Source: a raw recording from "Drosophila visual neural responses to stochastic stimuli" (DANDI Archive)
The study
The authors image neurons of the motion-detection circuit in the optic lobe of living Drosophila by two-photon microscopy while the flies view visual stimuli. They alter ion channel expression in single cell types to ask how the timing of excitatory and inhibitory inputs relates to the speed tuning of the direction-selective T4 and T5 cells. Mi1 is one of the excitatory medulla inputs to T4.

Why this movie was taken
It is one of many recordings in the collection, from a female control fly with no manipulation listed (Mi1_GC6f); other flies carry RNAi in Mi1. It was not chosen for what it shows and may be uneventful. One greyscale panel shows GCaMP6f in Mi1 neurons, brighter when calcium rises. The excerpt runs 0 to 59.69 s (195 frames, about 0.31 s apart), each the average of 4 raw frames, so faster changes are blurred; times assume 13 Hz. What was shown to the fly during the clip is not stored. Scale is not recorded, and the picture may be rotated or mirrored. Stored frames appear already motion-corrected, which can leave black margins and jumps. Horizontal stripes or uniform background flicker are probably stray stimulus light. Contrast is fixed, with 1 px smoothing; bleaching is uncorrected.

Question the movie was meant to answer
Does calcium in control Mi1 neurons change over time during a visual stimulus session, and if so where and how fast?

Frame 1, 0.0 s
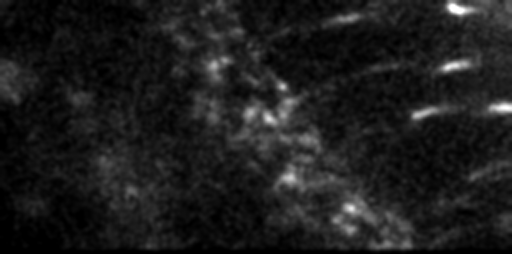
Mi1 neurons are columnar cells of the fly's medulla, roughly one per column, each sending a process through the layers with arbors mainly in M1, M5 and M9/10. From other work, light increments reduce glutamate release from the lamina neuron L1, which contacts Mi1 dendrites in M1 and M5 (PMC6845231). This relieves inhibition through GluCl channels, with GABA acting too, so Mi1 depolarizes in a largely graded way. Calcium then enters through voltage-gated channels and promotes acetylcholine release onto T4 dendrites in M10. Because T4 compares inputs with different delays, the timing of Mi1's response helps set which speeds it prefers. This control fly provides the unmanipulated reference for flies carrying RNAi in Mi1.

Here, the Mi1 arbors form an oblique band of bright varicosities and finer branches crossing many columns. Beyond it lies a diffuse, weakly sampled second layer, and beyond that a rounded profile cut by the edge, with a fainter one below. Other control flies of this collection show the same order more clearly, with plump Mi1 cell bodies outermost, then two arbor bands. The rounded profiles are therefore probably Mi1 cell bodies, the diffuse layer M1 and the bright band M5. The slender parallel processes on the far side are probably Mi1 shafts heading for M9/10, whose arbors, the ones that drive T4, would then lie out of view.

GCaMP6f is bright in some varicosities and dim in their neighbours, but one frame cannot separate active calcium entry from differences in expression, membrane density or focus. This is therefore a starting level, not yet evidence of a visual response.

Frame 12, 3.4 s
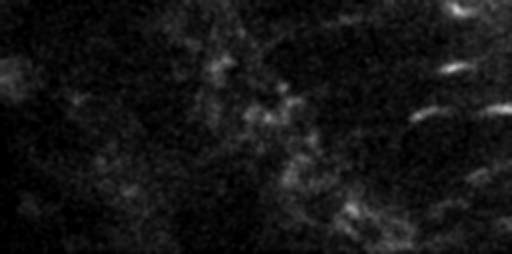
Mi1 calcium probably falls across many columns at once at the end of this interval. Until 2.8 s the varicosities fluctuate without a consistent direction. By 3.4 s GCaMP6f has dimmed along the whole arbor band, including clusters that were among the brightest 0.6 s earlier. The shafts lose signal too, though their brightest stretches stay prominent.

A shared drop is what a darkening over much of the visual field would produce: L1 releases more glutamate, GluCl channels hold Mi1 down, voltage-gated calcium entry declines, and buffers and pumps clear the rest. Acetylcholine release onto T4 would then fall. The speed is compatible with GCaMP6f decay, but the stimulus is unknown, so this cause is a guess.

Tissue movement is a rival explanation, since some shafts look doubled at 1.8 and 2.8 s. They are crisp again at 3.4 s, which argues against simple blurring but not a shift in depth. Less stray stimulus light could also contribute, because the background darkens as well.

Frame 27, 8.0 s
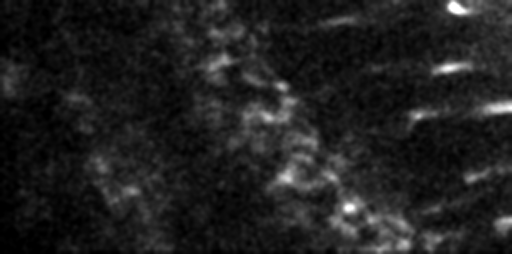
Mi1 calcium probably stays low for nearly 5 s, then rises across many columns at once. Through 7.7 s the arbors remain dim, with a brief hint of recovery toward one end of the band at 7.4 s. By 8.0 s GCaMP6f has brightened along the whole band, nearly doubling within a single 0.3 s step; fine branches between varicosities are visible again, and clusters in the second layer re-emerge.

A light increment over much of the visual field would do this: less glutamate from L1 closes GluCl channels, Mi1 depolarizes, and calcium enters quickly. The low period far outlasts GCaMP6f decay, so if it is neural, something was holding Mi1 down.

Movement remains a serious rival. The shafts brighten together with the arbors, as they would if the tissue returned to focus, and several intervening frames are smeared. Yet the shafts are fairly crisp at 4.9 and 6.5 s while the arbors stay dim, so in-plane blur alone does not explain the low state. The recovery also rules out bleaching as its main cause.

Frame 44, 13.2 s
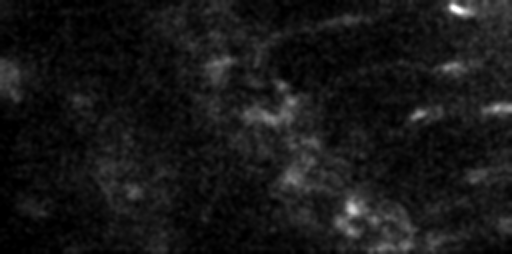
Mi1 calcium probably stays high for nearly 5 s, then falls across many columns within about a second. Through 12.3 s the arbors keep their GCaMP6f signal apart from brief dips; the largest, at 10.2 s, loses about 30% in a smeared frame and is gone by 10.8 s, so it is probably movement. By 13.2 s most of the band has dimmed and its fine branches have faded. From other work, Mi1 responses to a 5 s light step decay to a plateau within 2 s (PMC6845231), so a level this flat would fit repeated increments better than one step, though the stimulus is unknown. High and low periods now each last roughly 5 s, and the two drops are nearly 10 s apart. This hints at a timed stimulus, but one repeat is weak evidence.

The loss is uneven, which keeps movement in play. The arbor cluster near one end of the band stays fairly bright, and a thin curved process shows more of its length while other shafts dim. A calcium fall combined with a small depth shift would explain this mixture. The rounded profile, probably a cell body, still holds much of its signal, as a larger compartment that clears calcium more slowly would.

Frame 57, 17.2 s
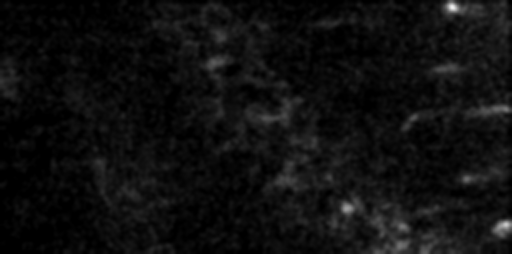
Mi1 calcium stays low across the arbor band for about 3.5 s, and the final change is probably the tissue moving to another depth rather than the neurons responding. From 13.8 to 16.6 s GCaMP6f in the varicosities wavers around a low floor without approaching the earlier high level, so calcium entry probably stays weak in these columns.

At 17.2 s the arbors fade further and their pattern changes: thin, loop-like outlines replace the familiar clusters. At the same moment one shaft shows a longer, hooked course, its neighbour shortens to a spot, and a compact profile brightens nearby. Calcium entry can brighten a neurite but cannot redraw its path in 0.6 s, so different stretches of Mi1 membrane have probably entered the optical plane.

The extra dimming therefore cannot be read as a calcium fall. If high and low states each last about 5 s, as the earlier ones did, the next rise is not yet due, so its absence here says nothing against a timed alternation.

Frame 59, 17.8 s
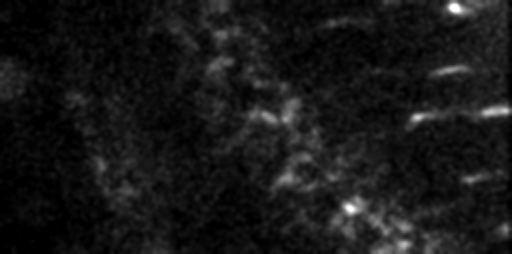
Mi1 calcium probably rises across many columns again. The tissue is still moving at 17.5 s, when arbors and shafts are smeared, but by 17.8 s GCaMP6f has brightened along the whole arbor band, in the second layer and in most shafts. This rise comes 9.8 s after the one at 8.0 s, matching the spacing of the two falls and a low state of about 5 s. A repeating light-dark stimulus would explain it: each brightening relieves GluCl inhibition and lets calcium into Mi1, probably raising acetylcholine release onto T4.

Some of the gain is refocusing. The shafts sharpen as they brighten, and the compact profile that appeared at 17.2 s dims while its neighbours gain signal, which a uniform calcium rise would not produce. The size of the response is therefore unreliable, though its timing is more persuasive. Movement locked to the stimulus could still mimic this rhythm.

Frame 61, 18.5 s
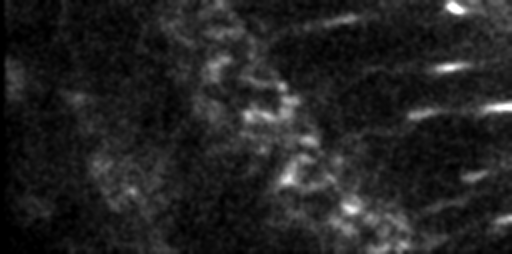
Mi1 calcium probably keeps rising across the arbor band, so the increase begun by 17.8 s builds over at least 0.6 s more rather than ending in one step. GCaMP6f strengthens at 18.2 s and again at 18.5 s in most varicosities, and fine branches linking them become continuous. Sustained depolarization with continuing calcium entry would do this, since GCaMP6f itself usually rises faster; repeated light increments are one possible drive.

The tissue is also still settling, and this accounts for part of the gain. One shaft shows a longer course and another enters from the edge, while the shaft that had looked hooked loses some brightness. The brightest varicosity near the lower end of the band barely gains, although its neighbours do. A calcium rise common to all columns should not skip it, unless it was already near its own ceiling. The gradual climb may therefore reflect refocusing as much as Mi1's own kinetics.

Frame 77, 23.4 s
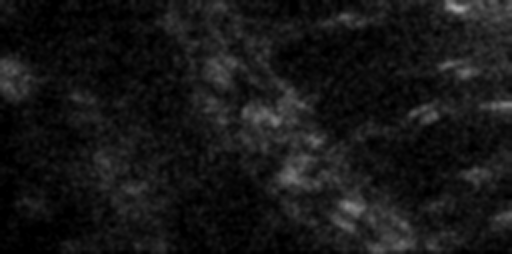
Mi1 calcium probably falls again across many columns, the third shared drop at close to 10 s spacing. After 18.5 s the climb stops: GCaMP6f sags modestly and recovers through 22.5 s, then by 23.4 s most varicosities and their fine branches have faded. High and low states each last about 5 s, so an externally timed light-dark alternation now looks more likely than chance tissue movement. Darkening would raise L1 glutamate release, hold Mi1 down through GluCl and probably reduce its drive to T4.

The depth of this fall is not trustworthy. Several shafts appear doubled at 23.4 s, so the tissue moved while the frame was being averaged, spreading their signal. The rounded profile, probably an Mi1 cell body, has lost only about a fifth of its brightness by now. Calcium probably falls more slowly there than in the thin arbors, because a cell body has more volume to clear for its membrane area. Whether the arbors stay dim once the shafts sharpen will help separate calcium from movement.

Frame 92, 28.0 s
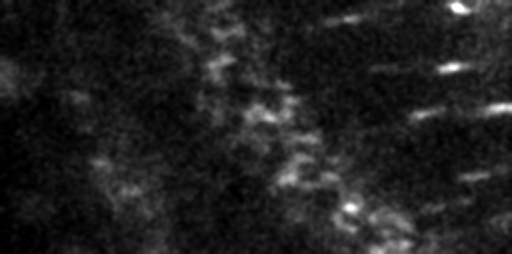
Mi1 calcium probably rises across many columns for the third time, and this is the clearest case so far. The test left open by the last fall now favours calcium: at 24.0 and 27.1 s the shafts are sharp, yet the arbors remain dim. From 27.1 to 28.0 s, GCaMP6f brightens along most of the band and in the second layer, nearly all of it in the last 0.3 s. The arbors gain about 80% and the shafts, sharp at both times, about 45%. Refocusing alone would not easily favour arbors this way, though a small depth shift could still contribute.

The rise comes about 10 s after the last, as an alternating light stimulus would predict. Mi1 would then depolarize as L1's glutamatergic inhibition lifts. Calcium changes more in the arbors than in the shafts, perhaps because thin branches have more membrane, and so more channels, for their volume. If this band is M5, these branches receive L1's input and are not the endings that contact T4.

The columns are not equal. The brightest varicosity near the lower end was already strong by 26.5 s and gains little, perhaps from high resting calcium, dense expression or focus.

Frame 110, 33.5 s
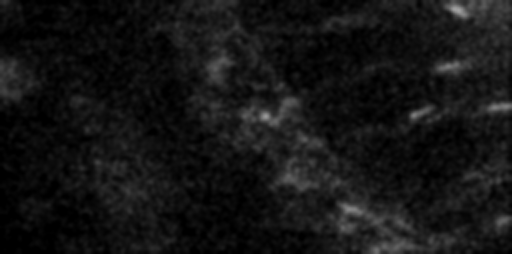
Mi1 calcium probably falls across many columns for the fourth time, about 10 s after the last fall. Falls near 3, 13, 23 and now 33 s keep a rhythm too regular for random movement, so an external light-dark cycle is the likeliest driver, although the stimulus is not stored. GCaMP6f stays high through 32.9 s; a dip at 32.3 s reverses within 0.6 s and is not the start of the fall. The arbors then lose about 40% of their signal by 33.5 s. Renewed L1 inhibition would reduce calcium entry and probably Mi1's drive to T4.

Movement still distorts the size, but only partly. At 28.9 and 29.5 s the shafts double and the arbors dim by a tenth to a fifth, then recover by 29.8 s, so blur of this kind costs less than the fall at 33.5 s. By then the shafts are narrow again but dimmer, and the brightest varicosity becomes a faint streak, suggesting a depth shift on top of the calcium fall. A darker background fits less stray light, but that cannot explain the lost contrast of the varicosities. The probable cell body beyond the second layer is dimming too, with about a quarter of its signal gone, again more slowly than the arbors.

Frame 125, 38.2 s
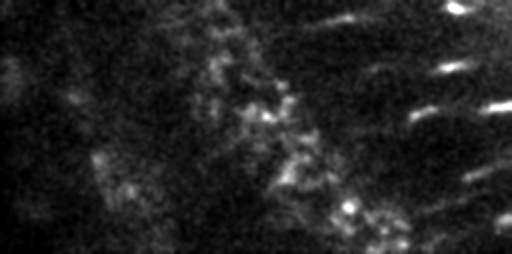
Mi1 calcium probably rises across many columns for the fourth time, at 38.2 s, keeping the roughly 10 s spacing of the rises at 8.0, 17.8 and 28.0 s. Before it, the arbors stay dim for a little over 4 s. At 34.5 and 35.1 s the shafts are mostly sharp yet the arbors are still low, as expected if L1 inhibition were holding Mi1 down rather than focus being lost. Between 37.5 and 38.2 s, GCaMP6f then brightens along the whole band and in the second layer, consistent with rapid calcium entry as that inhibition lifts.

Refocusing inflates this rise, because the shafts were smeared at 36.6 and 37.5 s. Against the sharper 35.1 s view, though, the arbors still gain clearly. The brightest lower varicosity gains strongly this time, so a fixed ceiling is unlikely to explain its earlier weak gains; focus probably contributed. The probable cell body beyond the second layer has also begun to brighten, by roughly half over its level just before, but it is further from its full level than the arbors. It therefore shares the rise with a delay, as slower calcium build-up in a larger compartment would give.

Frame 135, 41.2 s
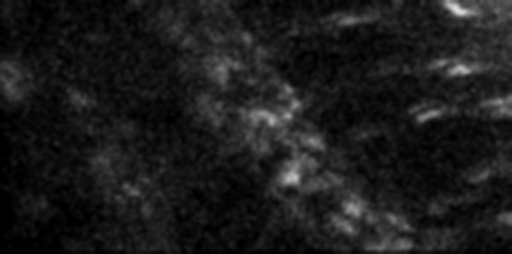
Mi1 calcium probably stays high for at least 1.5 s after the rise, and the later dimming is at least partly tissue movement. GCaMP6f holds through 39.7 s in most arbors, as continued depolarization and calcium entry would allow. It then sags unevenly: by 40.6 s the brightest lower varicosity has lost its compact peak while several neighbours change little. Partial decay of Mi1's response could contribute, but a calcium fall shared across columns should not single out one varicosity.

By 41.2 s the whole band is dimmer, yet several shafts are doubled, so their signal and the arbors' is smeared. The probable cell body beyond the second layer keeps brightening after the arbors have levelled off and peaks near 39.7 s, about 1.5 s into the high state, as slowly accumulating calcium would. The 10 s rhythm puts the next fall near 43 s, so this dip is not counted as one.

At 38.8 and 39.7 s, thin curved processes extend from shafts toward the arbor band, supporting their identity as Mi1 neurites supplying this layer.

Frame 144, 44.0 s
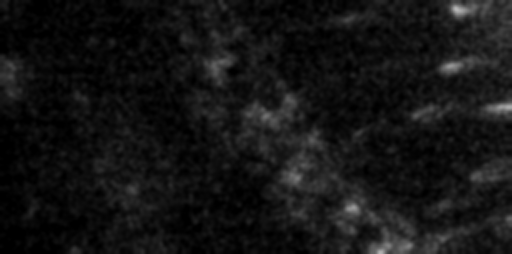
Mi1 calcium probably falls across many columns for the fifth time, at the 43 s predicted from the 10 s rhythm. First the arbors recover: by 42.2 s the varicosities and shafts are bright and sharp, so the dip at 41.2 s was mostly movement and Mi1 was still in its high-calcium state. GCaMP6f dips by about a fifth at 42.5 s and partly recovers at 42.8 s while focus holds, so that is not yet the fall. After a smeared frame at 43.1 s, when the drop is under way, the shafts are fairly narrow again by 43.7 s, yet the arbors and the second layer stay much dimmer. Renewed L1 inhibition closing off calcium entry would do this, with pumps and buffers clearing the rest over about a second.

By 44.0 s part of the further loss is probably a depth shift: a long shaft near the lower end of the band becomes continuous and the adjoining arbor cluster stays bright, while neighbouring varicosities fade. The shafts have also dimmed, so the size of the calcium fall remains uncertain.

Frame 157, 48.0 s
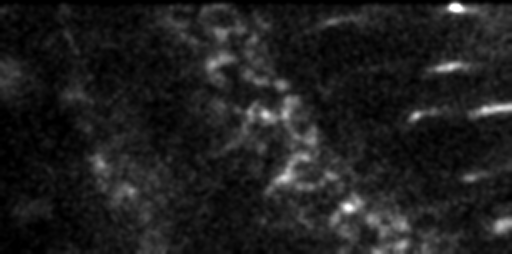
Mi1 calcium probably rises across many columns for the fifth time, by 48.0 s, close to 10 s after the last rise and where the 10 s rhythm placed it. The arbors first stay low for a little over 4 s. At 46.2 s most shafts are narrow and fairly bright, yet GCaMP6f in most arbors is still weak, which supports Mi1 being held down, perhaps by L1 inhibition through GluCl. Between 47.7 and 48.0 s, GCaMP6f then brightens along the whole band and in the second layer, as rapid calcium entry on depolarization would produce. Against the sharp view at 46.2 s, the arbors gain about half and the shafts about a quarter.

The tissue also moved, so the size of this rise is inflated. Compared with the blurred frames just before it, several shafts brighten and sharpen as much as the arbors do, and fine branches now form crisp loops, including one at the upper end of the band that was barely visible before. Calcium can reveal dim branches but not sharpen their outlines. The probable cell body beyond the second layer has gained little yet, as in earlier rises, where its signal built up over the following second.

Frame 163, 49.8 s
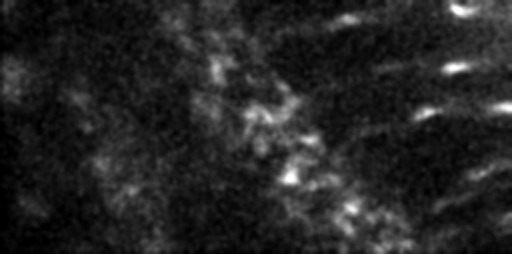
Mi1 calcium probably stays high across many columns for the 1.8 s after the rise, while the tissue drifts to a slightly different position. The overall GCaMP6f level in the arbors is largely kept, as sustained depolarization with continuing calcium entry would allow, and their brightness at 49.8 s argues against a shared fall. The shallow dip at 49.2 to 49.5 s coincides with smeared arbors and shafts and reverses as they sharpen, so it is mostly movement.

The drift explains the uneven changes in the band. From 48.3 to 48.9 s the fine loops at the upper end fade, while shafts lengthen and thin neurites appear between them and the arbors; a further process enters near the lower end. One mid-band varicosity is more compact and brighter by 49.8 s, but with the plane changing this need not mean stronger calcium entry in that column.

The probable cell body beyond the second layer behaves differently: it gains more than half over its level at 48.0 s while the arbors are nearly level. It did the same after the previous rise, so this is probably the delayed filling of a larger compartment with calcium.

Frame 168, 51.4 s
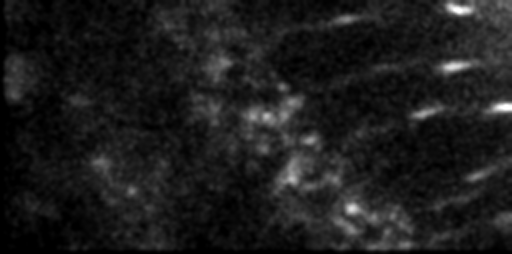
Mi1 calcium probably remains elevated through 51.4 s, and the last frame is no more than a brief dip. GCaMP6f softens slightly in most arbors from 50.2 to 50.8 s, but at 51.1 s the varicosities and their linking branches are clear again. They then lose about 15% within one frame, and the second layer and the shafts dim by about the same fraction while the shafts stay narrow. In-plane blur would widen the shafts, and a decaying light response would be expected to weigh on the arbors more, so shared flicker or a small depth shift fits better than a calcium fall. The 10 s rhythm puts the next fall near 53 s.

Depth is probably changing: the compact mid-band varicosity noted at 49.8 s loses its peak and opens into a curved branch, so its brightness was partly focus. At 51.1 s the uppermost long shaft curves down to the band, again supporting that these shafts are Mi1 processes supplying the arbors.

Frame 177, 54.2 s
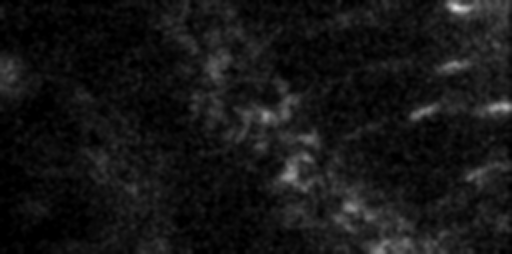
Mi1 calcium probably falls across many columns for the sixth time, within about 0.6 s and close to the 53 s the 10 s rhythm predicted. GCaMP6f regains its high level by 51.7 s, so the dip at 51.4 s was flicker or movement, and most arbors are still bright at 52.9 s. Signal then drops at 53.2 s and is much lower along the band and in the second layer by 53.5 s. Darkening would do this if renewed L1 inhibition closed off calcium entry, leaving pumps and buffers to clear the rest.

At 54.2 s, fine arbor branches are crisp yet dim, which argues against blur as the main cause. Depth still contributes: the lower shafts fade, while an arbor cluster at the band's lower end stays fairly bright. The probable cell body beyond the second layer is still recognizable but has lost about 40% of its signal, so it shares the fall; at 53.2 s it had dimmed less than the arbors, again lagging them. Less stray light could explain some background darkening.

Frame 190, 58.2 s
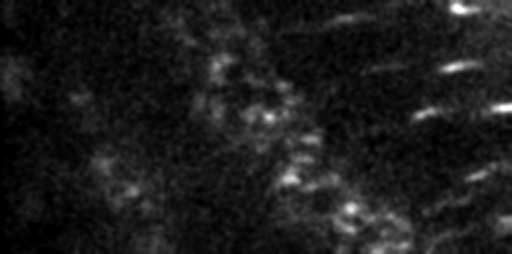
Mi1 calcium probably begins its sixth rise across many columns by 58.2 s, 10.2 s after the last rise and again on the roughly 10 s rhythm. The arbors first stay low for about 4 s, with no steady climb. At 55.4 s several shafts are as sharp and nearly as bright as at 58.2 s, yet GCaMP6f in most arbors is much weaker, so lost focus alone does not explain the low state. Between 57.8 and 58.2 s the band and the second layer brighten together by about half, as expected if L1 inhibition lifts and calcium enters the arbors. If the same depolarization reaches Mi1's endings in M10, acetylcholine release onto T4 would probably rise too.

Refocusing adds to the gain: adjoining branches separate into crisp outlines, and the uppermost shaft and finer neurites near the band's lower end become clearer. The brightest lower varicosity had already regained a compact peak by 54.8 s, blurred at 56.9 s and sharpened by 57.5 s, all while calcium was low elsewhere, so its shape follows focus. Its brightness still tends to be about 50% higher in high states than in low ones, so it probably carries the calcium signal too.

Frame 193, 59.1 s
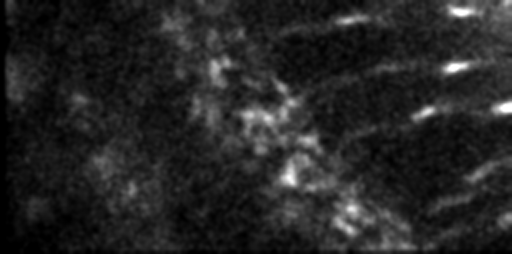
Mi1 calcium probably completes its sixth rise across many columns and then stays high. GCaMP6f gains roughly another fifth by 58.5 s in the arbors, the second layer and the shafts together, reaching the level of earlier high states, and holds through 59.1 s with no shared fall. The frame at 58.2 s therefore probably caught the rise halfway. Continued depolarization, with calcium entry balancing its removal, would hold the plateau. The clip ends before the next fall, due near 63 s, so this cycle cannot be completed.

The tissue also shifts sideways just after the rise, so the extra gain is not a clean measure of calcium. Thin neurites now run from two upper shafts almost to the arbor band, where only short pieces showed at 58.2 s, and separate bright patches in mid-band join into one curved branch. The brightest lower varicosity meanwhile loses some of its compact peak, and the second layer becomes more diffuse. A slightly different optical plane explains these changes of pattern better than calcium. The newly traced neurites again support the shafts being Mi1 processes that supply these arbors.

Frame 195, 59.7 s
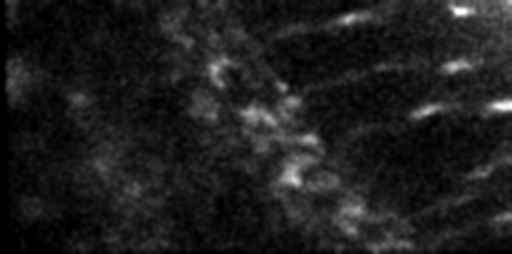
Mi1 calcium probably remains in its high state as the clip ends, and the final dimming looks mostly like tissue movement. GCaMP6f in the main varicosities holds through 59.4 s, when thin neurites from three shafts reach closest to the arbors. By 59.7 s most arbors and the possible second layer have softened, but the neurite from the third shaft fades while that shaft's bright stretch lengthens, and a faint closed loop replaces separate spots beside the brightest mid-band varicosity. A shift in depth with some blur explains this reshaping better than reduced calcium entry. One frame, over 3 s before the fall due near 63 s, is too little to call a decline, though a small decay cannot be excluded.

Across the clip, Mi1 calcium probably alternates about every 5 s, shifting in many columns within about a second. L1-driven light responses are the likeliest cause, but without the stimulus record and with movement throughout, amplitudes and column differences remain unreliable.

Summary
Mi1 neurons relay light increments through the medulla to T4. From other work, brightening lowers L1 glutamate release and relieves GluCl inhibition, with GABA contributing (PMC6845231); Mi1 depolarizes, calcium enters its arbors, and acetylcholine release onto T4 increases. This movie shows only the calcium step, through GCaMP6f. By comparison with other control flies, the bright arbor band is probably M5, the diffuse layer M1 and the rounded profiles Mi1 cell bodies; the M9/10 arbors that drive T4 are probably out of view.

Mi1 calcium probably alternated between high and low states shared by many columns. The arbors began bright and dropped at about 3.1, 12.9, 23.4, 33.2, 43.1 and 53.2 s. They brightened by about 8.0, 17.8, 28.0, 38.2, 48.0 and 58.2 s. Each state lasted close to 5 s, and most switches took under a second. High states were about 1.7 times as bright as low ones, by display brightness. The clip ends in the sixth high state.

A repeating light-dark stimulus acting through L1 is the likeliest driver, but this is inferred. Two other control flies also vary with a period near 10 s, which favours a programmed stimulus. The tissue moved throughout, sometimes reshaping neurites, so response sizes are unreliable.

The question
Partly answered. Mi1 calcium probably changes over time in both arbor layers and the shafts across many columns together, and with a delay in the probable cell bodies. Arbor signal switches within about 0.3 to 0.9 s and repeats about every 10 s. Lost focus does not explain it: shafts are nearly as sharp in low states as in high ones, the arbor pattern is much the same in both, and in the rise from 27.1 to 28.0 s arbors gained about 80% against 45% for sharp shafts. The tissue does shift sideways on the same cycle, often just after a rise. Yet within a state, frames with and without a clear shift differ by only a few percent in arbor signal. Depth shifts cannot be excluded. Stray light alone would add evenly, whereas the gain is several times larger in arbors than in the space between. A visual cause cannot be confirmed without the stimulus record, and frame averaging hides faster kinetics.

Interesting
1. Mi1 calcium stays high for about 5 s with little consistent decay, whereas published Mi1 responses to a 5 s step decay to a plateau within 2 s (PMC6845231). This could mean repeated increments during each high state, sustained depolarization, or a layer difference. Slow clearance is less likely, because the falls take under a second or so. Confidence is moderate for the plateau and low for the cause. Single light steps of different lengths, imaged faster alongside voltage, would test it.

2. Mi1 arbors gained more than shafts at 28.0 s and, against a sharp earlier view, at 48.0 s. Calcium changes may be larger in thin branches, which have more membrane for their volume, or where L1 contacts them. Confidence is low to moderate because focus varies. Co-expressing a calcium-insensitive red marker and comparing ratios, then mapping tagged calcium channels, would test it.

3. The probable cell body beyond the second layer follows every cycle but lags. It has made about a third of its rise when the arbors are nearly full, and needs roughly 1 to 1.5 s to rise or fall. A large compartment with little membrane for its volume, or calcium spreading in from the neurite, would do this. Confidence is moderate for the lag, since it repeats in six cycles, and low for the cause. Faster imaging of cell body and arbors of single labelled Mi1 cells would test it.

